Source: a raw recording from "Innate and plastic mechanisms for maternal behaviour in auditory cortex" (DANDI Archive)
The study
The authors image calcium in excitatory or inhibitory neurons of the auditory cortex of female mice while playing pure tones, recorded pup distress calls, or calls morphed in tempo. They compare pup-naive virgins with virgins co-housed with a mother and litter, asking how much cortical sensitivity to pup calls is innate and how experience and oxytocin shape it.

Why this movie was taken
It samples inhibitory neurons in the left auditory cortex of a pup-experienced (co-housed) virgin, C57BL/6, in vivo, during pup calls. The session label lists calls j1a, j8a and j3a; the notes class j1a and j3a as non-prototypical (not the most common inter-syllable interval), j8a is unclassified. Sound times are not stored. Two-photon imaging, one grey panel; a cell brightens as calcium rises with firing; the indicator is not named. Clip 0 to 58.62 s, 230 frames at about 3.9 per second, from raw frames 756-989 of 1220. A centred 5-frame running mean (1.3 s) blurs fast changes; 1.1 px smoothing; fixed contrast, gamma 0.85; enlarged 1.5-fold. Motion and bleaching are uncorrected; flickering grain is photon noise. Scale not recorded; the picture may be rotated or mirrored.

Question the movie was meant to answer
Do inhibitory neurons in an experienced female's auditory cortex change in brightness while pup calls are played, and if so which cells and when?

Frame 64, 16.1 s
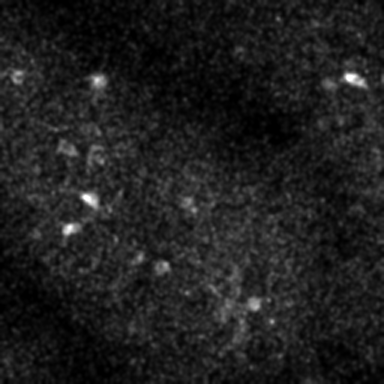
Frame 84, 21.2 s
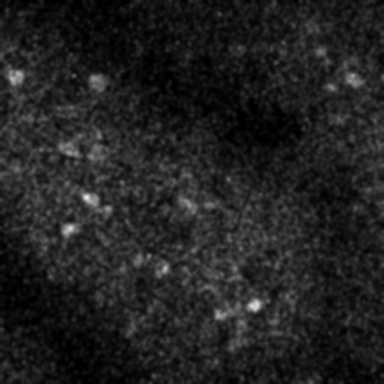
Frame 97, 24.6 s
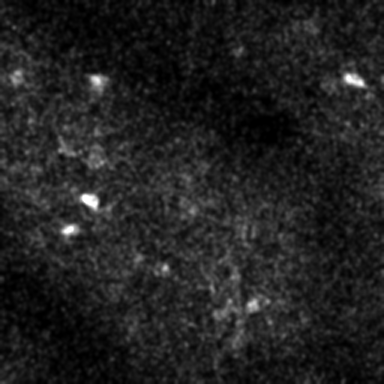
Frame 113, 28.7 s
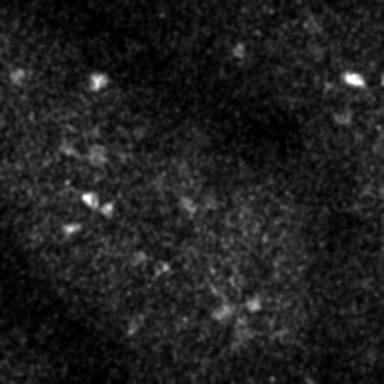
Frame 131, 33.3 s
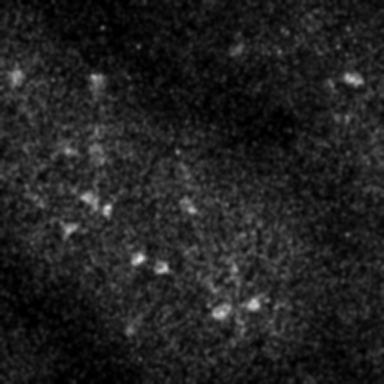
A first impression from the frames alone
A fixed order: second-set and neuropil activity comes just before first-set bursts, and the largest wave precedes the largest burst. Frames and earlier measurements: second-set cells peak at about 13.3-13.6 s before the first set's half-rise at 14.3 s, at 21.8 s before 23.5 s, at 32.8-33.5 s before 34.0-34.6 s, at 42.5-42.7 s before the climb from 44 s, and at 56-57.9 s around the climb that starts near 57.3 s. This is more than alternation, because it is an order that repeats. The strongest neuropil wave sampled (42.5 s) precedes the widest and longest burst (46-53 s). The burst at 9.2 s is an exception, since the nearest second-set activity is several seconds earlier. Inference: the first set may rebound when second-set inhibition stops, a slow arousal cycle may pass through interneuron subtypes in sequence, or sound onset may drive one set and a sustained or later response the other. A handful of events in one clip cannot separate these.

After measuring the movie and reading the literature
Bursting inhibitory cells switch on around tissue shifts
The proposed fixed order between two groups of inhibitory cells is not supported in this one-minute clip: the groups take turns, and six of the seven burst starts fall within a second or so of a tiny shift of the tissue, which may mean that the mouse moved.

The first reader proposed that one set of inhibitory cells, with the neuropil, fires just before another set bursts, and that bigger waves precede bigger bursts. No call times, pupil, running or cell types exist here, so causes stay untested. I re-measured three first-set and four second-set cells after linearising, motion correction and background subtraction.

The activity is real. The three first-set cells burst together (r 0.80-0.84), and the second set is low when they are high (r = -0.46), partly because the sets were picked that way. The order is not supported. The two sets' correlogram is symmetric (asymmetry 0.02, p=0.95), and the second set is clearly raised before two of six onsets. Four of six onsets do have a preceding peak, but chance gives 2.3 (p=0.16). Wave size does not predict burst size over six events (rho 0.09 and 0.41), though so few cannot exclude a moderate link.

The same measure does find leads. Neuropil precedes the bursts by about 2.3 s (p=0.011), but not after image displacement is regressed out (p=0.38), whereas time-shifted displacement leaves it. Displacement itself leads the bursts by about 1 s (p=0.004): six of seven onsets fall within 1.5 s of an excursion (chance 2.9, p=0.039), all three bursting cells show it, no single excursion carries it, and the second set goes the opposite way (p=0.033). Cells that do not burst show the same excursions, and two bursts examined outlast them.

Against this reading: the test is post hoc; at 9.5 s the burst ends with the excursion; at two events the two coincide; the last onset comes before its excursion; one excursion has no burst and two fall inside bursts; sharpness correlates 0.37 with the bursts. I infer a movement or arousal switch at about 50%. In two more movies of this mouse 5 and 3 of 12 cells brighten after displacement, in three other mice 0, 2 and 1.

Sound is the main rival. In two other mice the neuropil repeats every 10.24 s, probably the call schedule. On that inferred clock four of five claimed second-set peaks come at 0.8-2.6 s and five of seven onsets at 1.3-4.0 s, as a sound-driven sequence would; none is significant (p=0.15 and 0.35).

Opposite state modulation of neighbouring cells in mouse auditory cortex is reported (PMC10216262), and anticorrelated interneuron types in V1 (PMC9279161). The source paper could not be opened. What remains is a known kind of alternation, not a new sequence.

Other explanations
1) Rebound after second-set inhibition (about 5%). For: alternation; two strong pairs (13.6 then 14.8 s; 42.8 then 44.8 s). Against: no net lag, raised B before only 2 of 6 onsets, no repeat. Cannot be tested without perturbation.

2) Sound drives B and neuropil, and A answers later (about 20%, raised from the first version). For: in two other mice neuropil repeats best at exactly 40 frames (10.24 s) at nearly the same raw-frame phase (5 and 7; p=0.010 and 0.002), a likely call schedule. On that clock 4 of 5 claimed B peaks fall at 0.8-2.6 s and 5 of 7 A onsets at 1.3-4.0 s, the order this rival predicts. Against: Rayleigh p=0.15 for the claimed B peaks, 0.99 for all nine composite B peaks, 0.35 for A onsets, 0.39 for excursions; folding gives p=0.88, 0.64 and 0.11 for B, A and neuropil. About six cycles give little power; the clock is inferred and may not apply here. It could also combine with movement.

3) Motion or focus artefact in A (about 10%). For: coincidence with excursions, sharpness r=0.37. Against: same-time r=0.21, two bursts outlasting the excursion, B going the other way.

4) Chance alignment of slow traces, for the movement link as well (about 15%). For: one minute, seven onsets, post hoc. This is also my best account of the specific B-then-A list, since 2.3 of 6 onsets have a preceding B peak by chance.

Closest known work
PMC10216262 (passages opened) is nearest: two-photon imaging of SOM and non-SOM cells in mouse auditory cortex, single cells positively or negatively modulated by running and pupil dilation. Same: area, method, mixed signs. Differs: it measured behaviour and marked SOM; no pup calls. Nothing secure is left as new here.

PMC9279161 (passages opened): V1 interneuron types at opposite ends of one transcriptomic axis are negatively correlated and differ in state modulation. Differs: visual cortex, identified types; no fixed temporal order in the passages read.

PMC5030095 (passages opened): VIP, SST and PV locomotion responses in V1, with some SST cells decreasing. Differs: visual cortex.

PMC6751373 (abstract only): movement and VIP activation in auditory cortex. PMC6338468 (abstract only): neuropil preceding somata, in striatal cholinergic interneurons.

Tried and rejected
Cross-correlograms for A/B and single B cells: no composite lead. Leave-one-wave-out and quadrant tests: the neuropil lead is not one event. Real and time-shifted motion regression: real motion removes it. Folding and Rayleigh tests on a 10.24 s cycle: found in two other movies, not here. Unsupervised split, high-passed and motion-regressed, in six movies: no ordered pair, the main movie included. Window registration without A cells and leave-one-excursion-out: displacement lead stands. Not possible here: all 1,220 raw frames, call times, pupil, running, staining, perturbation.

Data handling: the 5-frame mean (1.3 s) blurs both traces alike, so it cannot itself create a consistent lead but hides lags below about 1 s; a single plane cannot separate depth motion; fixed display contrast clips the brightest cell; a 59 s excerpt leaves six or seven events.

